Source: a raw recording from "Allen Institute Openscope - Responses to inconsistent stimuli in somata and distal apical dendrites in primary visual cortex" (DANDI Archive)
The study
Mice were habituated over days to repeating, consistent visual sequences; occasional inconsistent events were then introduced over several sessions during two-photon imaging of primary visual cortex, in layer 2/3 or layer 5 cell bodies or distal apical dendrites. The collection (50 sessions, 13 mice) was made to compare responses between compartments and across experience.

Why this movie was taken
It is one unselected excerpt and may be uneventful. Awake head-fixed male (Rbp4-Cre_KL100;Camk2a-tTA;Ai93, 111 days) on a running disc; layer 5 distal apical dendrites, 20 µm deep. GCaMP6f brightens when calcium rises. Left: fluorescence, fixed contrast. Right: rise above each pixel's clip median (dF/F, black 0%, white 72%; decreases not shown, dim pixels damped). Clip 0 to 47.58 s, 160 frames, about 0.3 s each (9 raw frames averaged, so faster changes are blurred); 1.04 µm pixels, 0.9 px smoothing, motion-corrected by the authors; bleaching uncorrected. Images A, B, C, D, then grey, 0.3 s each, repeat every 1.5 s from 0.8 s; mean orientation varies between repeats. An inconsistent image (other patch positions, orientation turned 90 degrees) replaces D at 19.7, 21.2, 22.7 and 24.2 s. Running, in 2 s means, was 13 to 21 cm/s; pupil diameter 0.64 to 0.73 mm.

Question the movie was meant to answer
Does dendritic calcium change during the image sequences, where and when, and does it differ around inconsistent images?

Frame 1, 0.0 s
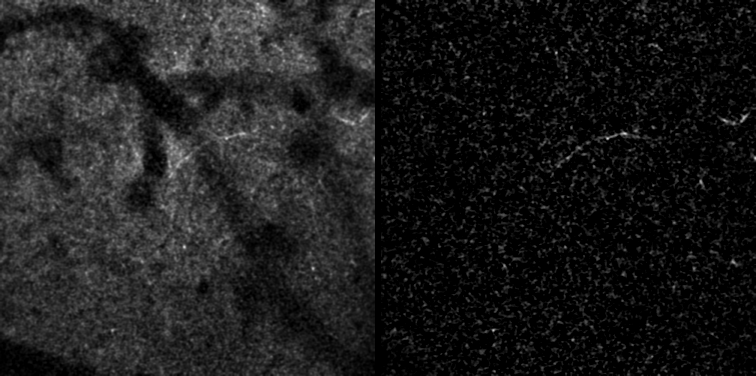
The tissue is layer 1 of primary visual cortex, just beneath the pia, where layer 5 pyramidal neurons spread their apical tufts. These cells have their bodies hundreds of micrometres deeper, and the tuft receives much of its input from higher cortical areas and thalamus, while basal dendrites take more of the feedforward drive. In other work, calcium enters tuft branches through NMDA receptors and voltage-gated channels during local spikes, plateau potentials or back-propagating action potentials. GCaMP6f reports that entry, not voltage itself. The experiment asks whether an unexpected image, arriving against a learned sequence, changes this tuft activity.

At the start, most of the tuft is near its resting calcium level: the labelled neuropil is a dim mesh, interrupted by blood vessels that contain no indicator and shade what lies below. One thin, curved dendrite is already active, its calcium raised along roughly 100 µm and most strongly near the middle, and a short V-shaped piece near the field's edge is raised too. The elevation along a continuous stretch suggests a regenerative dendritic event or back-propagating spikes rather than a single synapse, though one frame cannot separate these. The mouse is running, so arousal may contribute, and the inconsistent images are still almost 20 s away.

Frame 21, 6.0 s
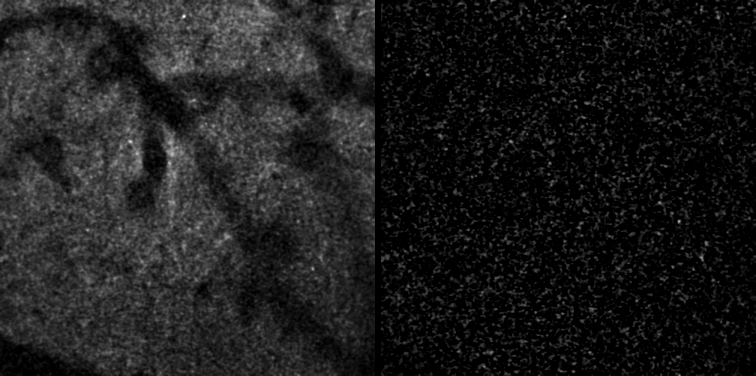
Calcium in the tuft rises in brief, sparse events, each carried by a different set of branches, while most of the neuropil stays near rest. The curved dendrite and V-shaped piece are back to baseline by 0.9 s. Segments on the near side of the oblique vessel rise at 1.8 s, and at 3.0 s a beaded branch at the field's far edge, beyond the large vessel, lights strongly. A straight dendrite running to the near-side edge follows, raised along roughly 90 µm at 4.2 to 4.5 s. From 4.8 to 5.1 s many separate segments are active, most strongly where the V-shaped piece lay, and at 5.4 s the field is quiet again. Loss within 0.3 to 0.6 s of each peak fits short calcium entry followed by extrusion and buffering, rather than a long plateau.

In other layer 5 cells of this area, branches of one tuft almost always rise together (PMC6974354), so these different sets probably belong to different neurons, each crossing the thin imaging plane in pieces. The events fall on different parts of the sequence: D at 1.8 s, C at 3.0 s, B to C at 4.2 to 4.5 s, and D to grey at 4.8 to 5.1 s. Orientation varies between repeats, however, so tuning could still contribute.

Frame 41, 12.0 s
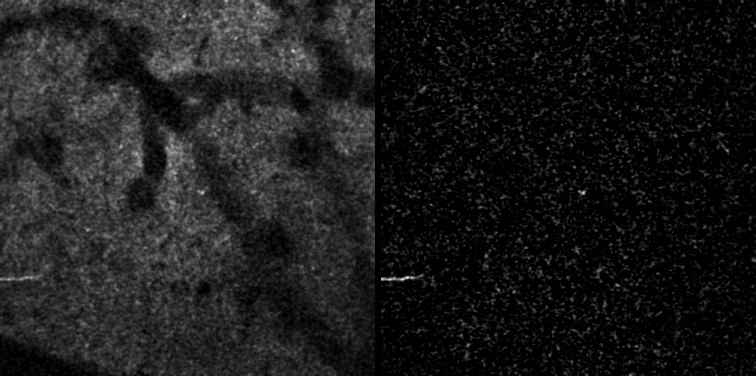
Tuft calcium continues to rise in short, sparse events, but now one set of branches returns. The curved dendrite and V-shaped piece of 0.0 s rise together again at 7.5 s, more weakly, so they probably belong to one neuron's tuft. Both peaks coincide with image C, which hints at a preference.

Other sets appear once. A broken chain beyond the oblique vessel is active at 6.3 s, and a thin chain beyond the transverse vessel at 8.1 s. At 8.4 s comes the widest event so far: a forked dendrite on the near side of the oblique vessel rises together with a short neighbour and several thin segments. These fade within about 0.6 s, while a short thick dendrite and a spot at the near-side edge peak at 8.7 s, remain bright at 9.0 s and have faded by 9.3 s. Their separate time course suggests a second neuron. A straight dendrite at that edge then rises at 11.7 s and is strongly active at 12.0 s along about 45 µm. Continuous rises of this length fit back-propagating spikes or regenerative events, not one synapse.

The neuropil is slightly higher across much of the field from 8.1 to 8.7 s, as weak shared input would produce. All of this precedes any inconsistent image in the clip.

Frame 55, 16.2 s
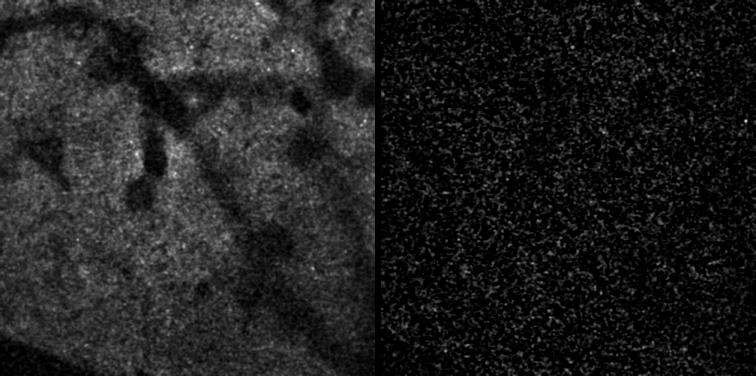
Tuft calcium keeps rising in small events, and several of the branches have been active before. At 13.5 s several thin, broken segments are active together on both sides of the transverse vessel. They include the chain seen at 8.1 s, so this is probably the same neuron's tuft invaded again by back-propagating spikes or a plateau. The rise is dim and covers less dendrite than the event at 8.4 s, and it is gone by 13.8 s. The straight dendrite active at 12.0 s is already quiet by 12.6 s.

At 14.7 s only a short piece beyond the vessel is raised. At 15.0 s the curved dendrite and V-shaped piece rise together for the third time, at about half to three quarters of their strength at 0.0 s and again during image C, which strengthens the hint of a preference. At 15.6 s scattered spots rise during grey, in an arrangement also present at 0.6 s, likewise in grey. They may be branches of one tuft crossing the plane.

At 16.2 s no branch stands out, but the neuropil across the field is about 5% brighter. Running had just slowed to a mean of 13 cm/s, so a change in behavioural state could have raised shared input. No inconsistent image has appeared yet.

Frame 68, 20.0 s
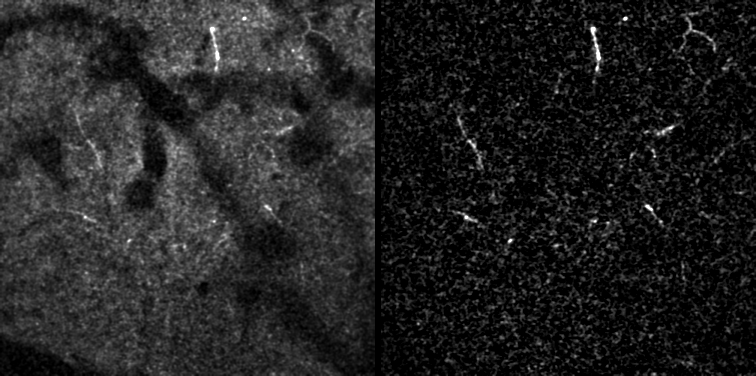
Around the first inconsistent image, tuft calcium rises in the widest strong event so far. The tuft is near rest at 19.5 s, apart from one spot. In the frame starting at 19.8 s, which covers the image itself, a straight piece and a forked branch beyond the transverse vessel begin to rise, and by 20.0 s they are bright and separate segments are active on both sides of that vessel. The neuropil rises about 5% across the field at the same moment. Active stretches tens of micrometres long fit regenerative events or back-propagating spikes, probably in several neurons.

Earlier, the tuft keeps its sparse pattern. Scattered beads along one edge rise from 17.1 to 17.4 s (grey to A). The curved dendrite and V-shaped piece return at 18.0 s, peaking during image C for the fourth time. A short curved piece at the near-side edge follows at 18.9 s (A), and the spot present at both 18.9 and 19.5 s may be a single spine or a branch crossing the plane.

The timing fits a surprise-related response. No event during the expected images so far covered even half as much dendrite, but one coincidence cannot exclude spontaneous activity or a change in running.

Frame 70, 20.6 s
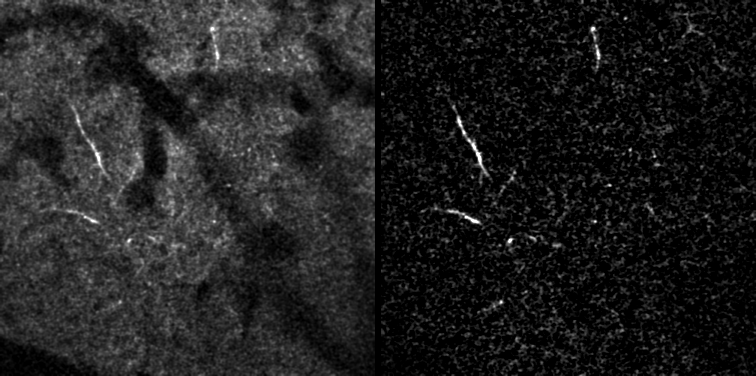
The wide calcium event peaks at 20.3 s and then declines, and its branches are staggered in time. The straight piece and forked branch beyond the transverse vessel started first, at 19.8 s. Two dendrites on the near side of the oblique vessel, weak at 20.0 s, become very bright along their length at 20.3 s, one for roughly 90 µm. Short branches farther down, a faint curved piece and several spots join them. By 20.6 s the early branches have fallen to about half their peak, while the late pair still holds roughly two thirds or more.

This stagger probably reflects at least two neurons recruited about 0.3 s apart. The late pair rise and fall together and may share a parent, but no connection is visible.

The pair was already rising at 20.0 s, before image A returned at 20.3 s, so A did not start its response, though it could help sustain it. Surprise, a response to the turned orientation and spontaneous activity all remain possible; the next inconsistent image, at 21.2 s, offers a test.

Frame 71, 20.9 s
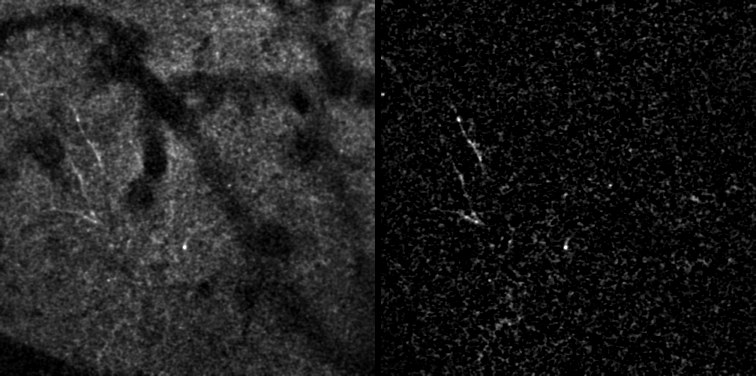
The wide calcium event is ending: within about 0.3 s the two late dendrites fall to roughly half their remaining signal, leaving thin, beaded traces, and the straight piece beyond the transverse vessel returns close to baseline. The drop fits calcium entry having stopped, with extrusion and buffering now dominating. The remaining beads may be thicker varicosities or spines, which give more signal when the shaft is only faintly raised.

New branches rise as the others fade. A thin dendrite runs between the late pair and meets the lower one near its brightest end. A spot with a short tail and a faint forked branch farther down brighten with it. The thin dendrite could be a sister branch recruited late, but its separate onset makes a crossing dendrite of another neuron likelier. Vessel outlines stay in place, so the exchange probably reflects calcium rather than focus, although a very small axial shift cannot be excluded.

These changes precede the second inconsistent image at 21.2 s, so they cannot be a response to it. The tuft will meet that image with some calcium remaining.

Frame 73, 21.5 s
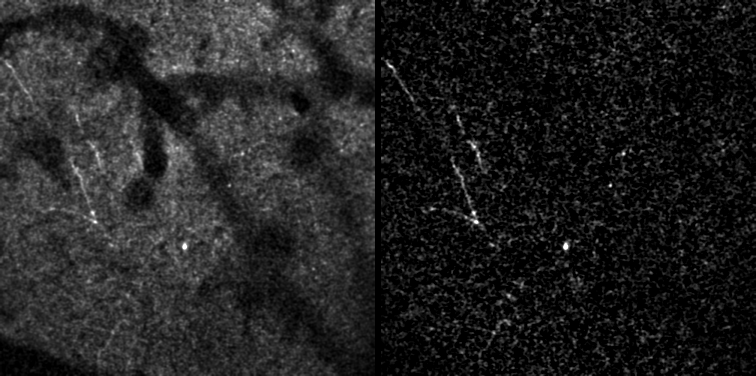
The thin dendrite first seen at 20.9 s now carries a strong calcium event of its own. At 21.2 s it is raised along roughly 200 µm, out to the field's edge and faint only midway, and a forked branch and spots farther along the same line are bright too. These parts rise and fall together, so they are probably one neuron's dendrite weaving through the plane, invaded by back-propagating spikes or a regenerative event. By 21.5 s the dendrite and forked branch have fallen to about half, while the spot nearby stays bright.

The long dendrite was rising before the second inconsistent image, so that image did not start its event.

The late pair behaves differently. It continues to clear until 21.2 s and then rises again at 21.5 s, about 0.3 s after the second inconsistent image began, while the neuropil brightens by about 5% across the field. This looks like renewed calcium entry at the start of a second response, with a delay similar to the first. Running has also slowed, averaging 13 cm/s over these two seconds, so a change in behavioural state could contribute.

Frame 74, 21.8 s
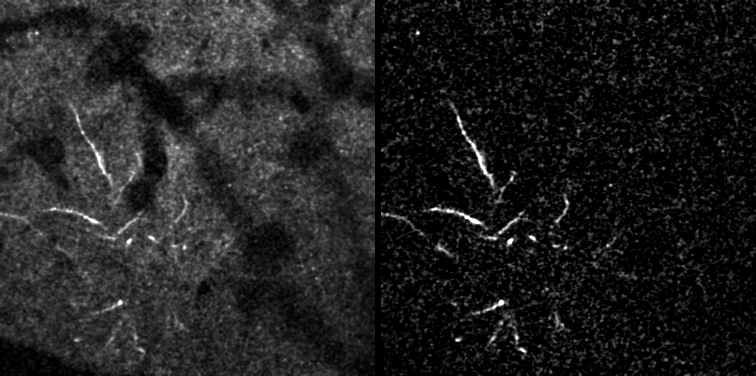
A second wide calcium event now peaks after the second inconsistent image, and it re-engages much of the first. The late pair from 20.3 s, already rising at 21.5 s, is again strongly raised along its length, one dendrite for roughly 90 µm. The short branches beside the vessel and farther down that joined it at 20.3 s return as well, with extra segments at the near edge. Almost all lie on the near side of the oblique vessel. The straight piece and forked branch beyond the transverse vessel, which led the first event, stay at rest.

In other layer 5 cells of this area, branches of one tuft rise together (PMC6974354), so the returning set is probably one neuron's tuft driven again by back-propagating spikes or regenerative events. The leading branches of the first event would then belong to another cell. The thin dendrite that peaked at 21.2 s has cleared.

The peak comes about 0.6 s after the inconsistent image began, as the first did, with onset about 0.3 s earlier and before image A returned. Repetition of both timing and branches strengthens the link to these images, but orientation and spontaneous reactivation remain possible.

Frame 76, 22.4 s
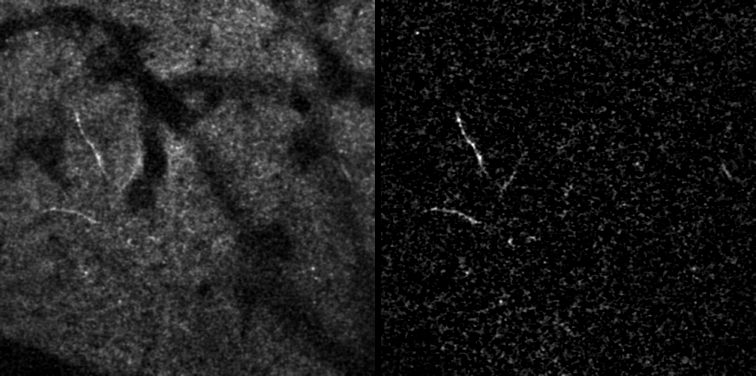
The second wide event is ending as calcium entry stops and clearance takes over. Its branches do not clear at one rate. At 22.1 s the pair is still close to its peak, while the connecting and lower branches have dropped to about half and the thin branch at the near edge to less than half. By 22.4 s the pair has fallen to about half its peak but is still traceable, with faint remnants of the branch beside the vessel and nearby spots; most other branches have reached baseline. A shared onset with unequal decay still fits one neuron's tuft, in which thicker or more strongly driven branches gained more calcium, though the thin plane hides any connection.

Images B and C bring no comparable new recruitment, only a faint short segment across the oblique vessel at 22.4 s. The third inconsistent image, at 22.7 s, will therefore arrive while the pair retains a little calcium, so only a renewed rise or new branches would suggest a response.

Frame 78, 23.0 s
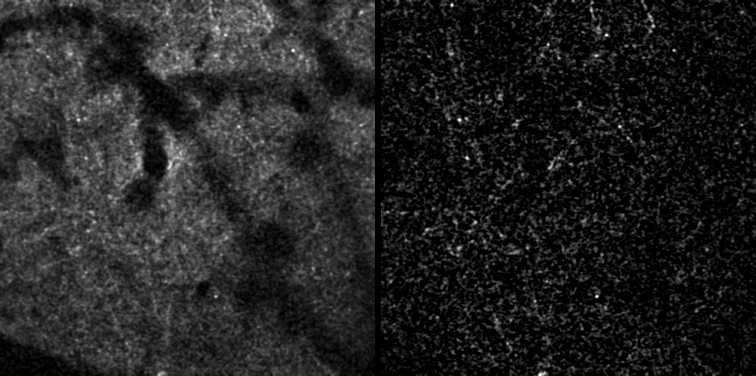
About 0.3 s after the third inconsistent image began, the tuft is starting to respond again. By 22.7 s the pair has fallen to faint, beaded traces and the rest is near rest, consistent with extrusion and buffering completing the decline. At 23.0 s the neuropil is about 5% brighter across the field, as at 20.0 and 21.5 s after the first two inconsistent images. Two thin, broken segments beyond the transverse vessel, a short one beside the nearer vessel branch and scattered spots are raised with it.

Weak shared input reaching many tufts at once would produce this, with calcium entry only beginning in the strongest branches. The vessels look sharper because the tissue around them is brighter; their outlines have not moved. The pair is barely raised, so the neuron that dominated the second event is not leading this one.

The first two events peaked about 0.6 s after their images, so a stronger rise may follow. A repeat at the same delay would favour a link to these images, though the turned orientation and a slower run still accompany them.

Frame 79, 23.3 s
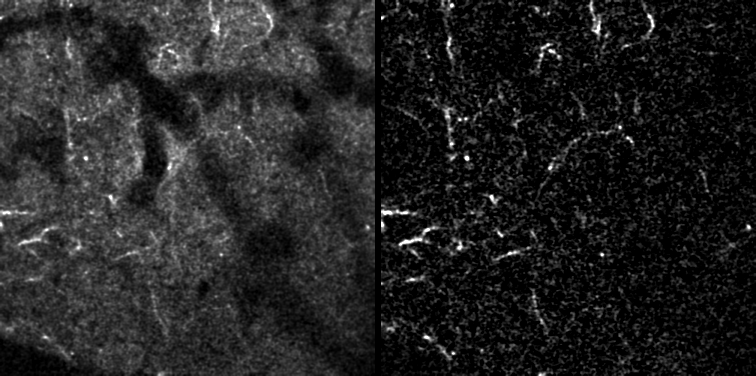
A wide calcium event now follows the third inconsistent image as well, recruiting many dendrites almost at once on both sides of the transverse and oblique vessels. It is the widest event so far. Two segments beyond the transverse vessel, faint at 23.0 s, become strong and continuous. A curved dendrite across the oblique vessel, lying beside but not on the one active at 0.0 s, is raised over roughly 100 µm. Several short, bright branches near the opposite edge, barely raised 0.3 s earlier, are now among the strongest. Such long stretches fit back-propagating spikes or regenerative dendritic events; the wide scatter probably involves several neurons, although one tuft could weave through the plane.

The faint segments at 23.0 s were this event's onset, before image A returned at 23.3 s. All three inconsistent images have now been followed by wide activity that begins within about 0.3 s and peaks at about 0.6 s, but the branches of the first two events are nearly silent here. A shared timing with changing cells strengthens the association, but A may add to this frame, and surprise remains inseparable from the turned orientation.

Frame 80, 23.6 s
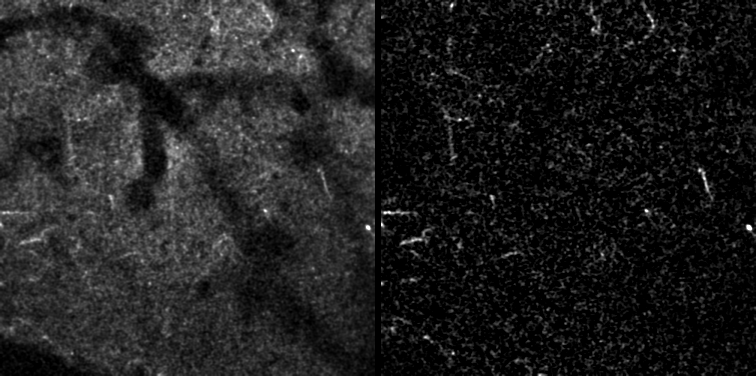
The third wide event is ending within about 0.3 s of its peak, as calcium entry stops in most branches and extrusion and buffering take over. The curved dendrite that crossed the oblique vessel is barely traceable, at about a quarter of its peak, and the two dendrites beyond the transverse vessel are reduced to thin, beaded remnants. The short branches near the opposite edge keep about half their signal and their shape, so they probably gained more calcium.

One short, straight dendrite on the far side of the oblique vessel moves the other way: faint at 23.3 s, it is now clearly raised along about 40 µm. A spot near the field's edge and a weaker one beside the oblique vessel brighten with it. Their shared later rise suggests one separate neuron, crossing the plane in three places. Neither image A nor the start of B brings a new wide event, which makes A alone a less likely cause of the one at 23.3 s.

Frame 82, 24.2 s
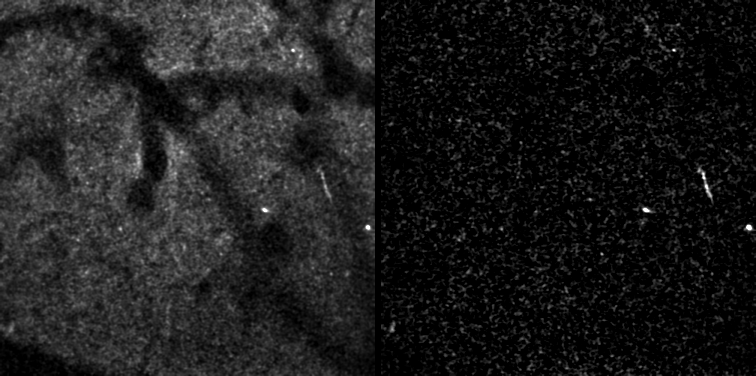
The third wide event is over: calcium entry has stopped in most branches, and extrusion and buffering have brought them back near rest. The short branches near the edge, still clear at 23.6 s, are almost gone by 23.9 s, and the beaded remnants beyond the transverse vessel have faded by 24.2 s.

A few sites do not follow this decline. The short, straight dendrite beyond the oblique vessel stays strongly raised for at least 0.6 s. The spot near the field's edge remains bright, and another beside the oblique vessel brightens steadily. Continued or repeated spiking probably keeps calcium entering there, perhaps in one late-active neuron, though no connection is visible. The spots could be spines or branches crossing the plane. A slight focus shift may contribute, but does not readily explain the dendrite's persistence.

No new wide recruitment accompanied B or C. The fourth inconsistent image is only beginning, so the mostly quiet tuft offers a cleaner test than the second or third did.

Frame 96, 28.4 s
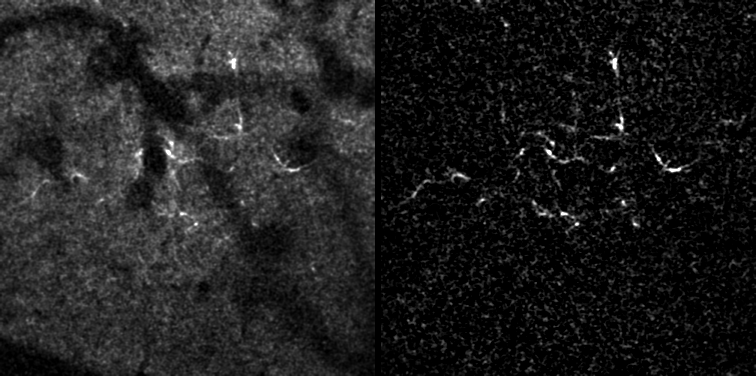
The tuft's response to the fourth inconsistent image is smaller and more local, and the largest event of this interval comes later, during expected images. The neuropil again brightens by about 4% at 24.5 s. At 24.8 s, about 0.6 s after the image began, several dendrites near the field's edge beyond the transverse vessel become active, as does a segment parallel to the short, straight dendrite, but much of the field stays quiet. They are still visible at 25.1 s and gone by 25.4 s. The straight dendrite and its two spots dim together to roughly half at 24.8 s, recover at 25.4 s and fade by 26.3 s. Their shared course over about 2.7 s fits one neuron firing repeatedly, rather than slow clearance, although a slight axial shift could also have dimmed all three while revealing the parallel segment.

The tuft is near rest through 27.8 s, apart from isolated spots and a short hooked piece. From 28.1 s, during B, many branches begin to rise, and by 28.4 s, as C begins, they are strong on both sides of the oblique vessel, including a strongly curved one. This probably involves back-propagating spikes or regenerative events in several neurons, or one weaving tuft. It shows that wide activity does not require an inconsistent image, though this event covers less dendrite than those that followed the first three.

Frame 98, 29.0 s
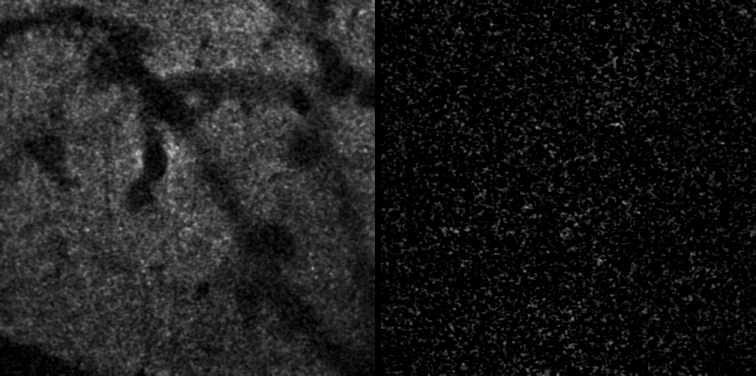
The wide event during expected images collapses within about 0.6 s, as calcium entry stops and extrusion and buffering return the tuft almost to rest. The decline is uneven at first. By 28.7 s the branches farthest to the near side of the oblique vessel are already lost, while the strongly curved dendrite and the straight one reaching toward the transverse vessel keep about three quarters of their signal. The straight dendrite has bright ends joined by a fainter stretch, so they probably belong to one process. By 29.0 s only faint traces remain there. Brief spiking is likelier here than a long plateau.

The expected image D, shown from 28.7 s, brings no new recruitment, and the neuropil stays at its usual level. This contrasts with the wide events and brighter neuropil that followed the first three inconsistent images in the same slot, though one quiet repeat is weak evidence and orientation also differed.

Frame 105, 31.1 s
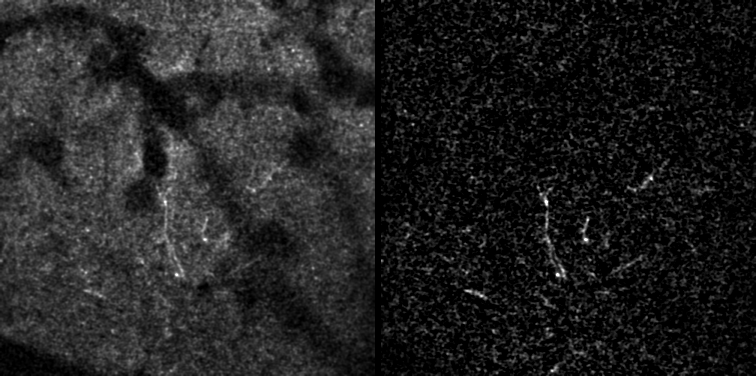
Tuft calcium returns in branches that were active together more than 20 s earlier, while only expected images are shown. After resting through 29.6 s, the tuft activates the short, thick dendrite at the near-side edge at 29.9 s, with its isolated spots, just as at 8.7 s. The dendrite peaks at 30.2 s and is still strongly raised at 30.5 s, so calcium entry was probably sustained or repeated. Thin, broken segments elsewhere join briefly, and by 30.8 s the dendrite is only a faint trace.

As it fades, the forked group of 8.4 s returns. From 30.8 s, and clearly by 31.1 s, the forked dendrite is active along roughly 100 µm with the same short neighbour and thin segments; a branch across the oblique vessel rises too. The same set of pieces returning together suggests one neuron's tuft, since branches of one tuft rise together in other layer 5 cells of this area (PMC6974354). The thick dendrite is probably another cell, because it followed the forked group at 8.7 s but precedes it now.

This moderately wide event near the A-to-B change, with about 4% brighter neuropil, again shows that inconsistent images are not required.

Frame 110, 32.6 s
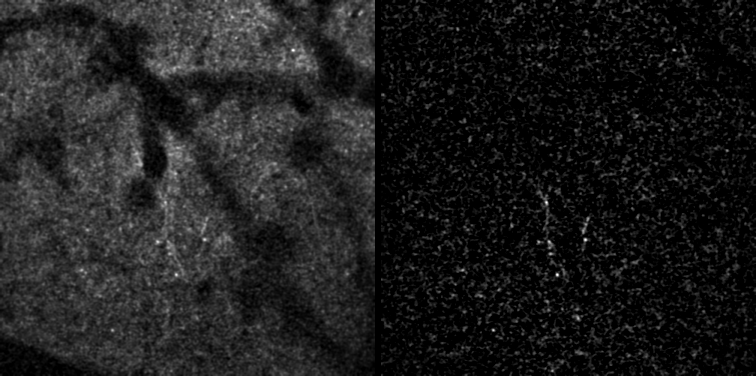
A group of tuft branches holds its calcium high for about 1.2 s, through images B to D, grey and the return of A, so no single expected image accounts for it. The forked dendrite strengthens by 31.4 s and stays at a nearly constant level along its length through 32.3 s, together with the short neighbouring dendrite. Two thinner segments nearby persist with them, more weakly. Repeated spiking or a plateau-like event probably kept calcium entering, since most branches fade within 0.3 to 0.6 s. The same set rose only briefly at 8.4 s, so the persistence comes from stronger or longer drive, not from slow clearance in these branches. The shared time course and repeated membership suggest one neuron's tuft, though no connection is visible.

Other branches behave differently. The one across the oblique vessel is already faint at 31.4 s, when a bright branch appears beyond the transverse vessel; that branch is mostly gone by 32.0 s and is probably another neuron's.

By 32.6 s the sustained group has fallen to about half and is reduced to beaded traces, as extrusion and buffering outpace entry.

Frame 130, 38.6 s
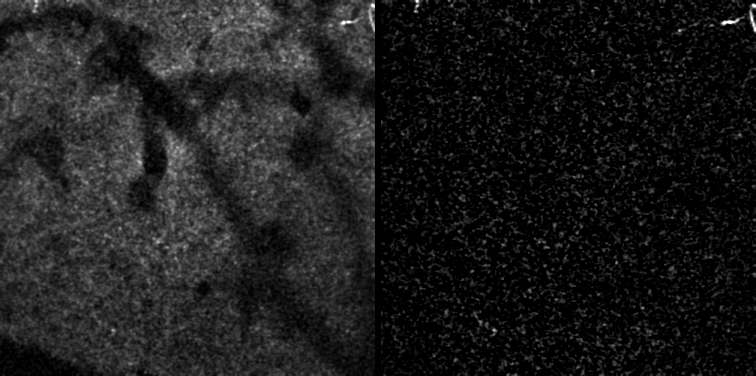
The tuft settles into a quieter stretch, broken by small local events and then a strong one at a corner of the field. The sustained group is no longer traceable by 33.5 s, as expected once extrusion and buffering outpace calcium entry. At 33.8 s a thin dendrite with branching lower pieces rises on the near side of the oblique vessel and fades by 34.4 s. The tuft is near rest at 34.7 and 35.6 s. A few spots rise near the near-side edge at 36.5 s, and a short hooked piece, faintly active at 27.5 s, is strongly raised at 36.8 to 37.1 s. The mouse kept running, so running alone does not keep the tuft active.

At 38.0 s, during grey, a curved dendrite cut off by the field's edge and a short branch beside it begin to rise beyond the transverse vessel. They peak at 38.3 s, as A appears, and remain intense at 38.6 s. Back-propagating spikes or a regenerative event, perhaps in one neuron, probably drive both. Because the rise starts before A, that image did not begin it. A beaded piece at the far edge, also raised at 33.5 s in grey, is active with them from 38.0 s, suggesting a branch reactivated.

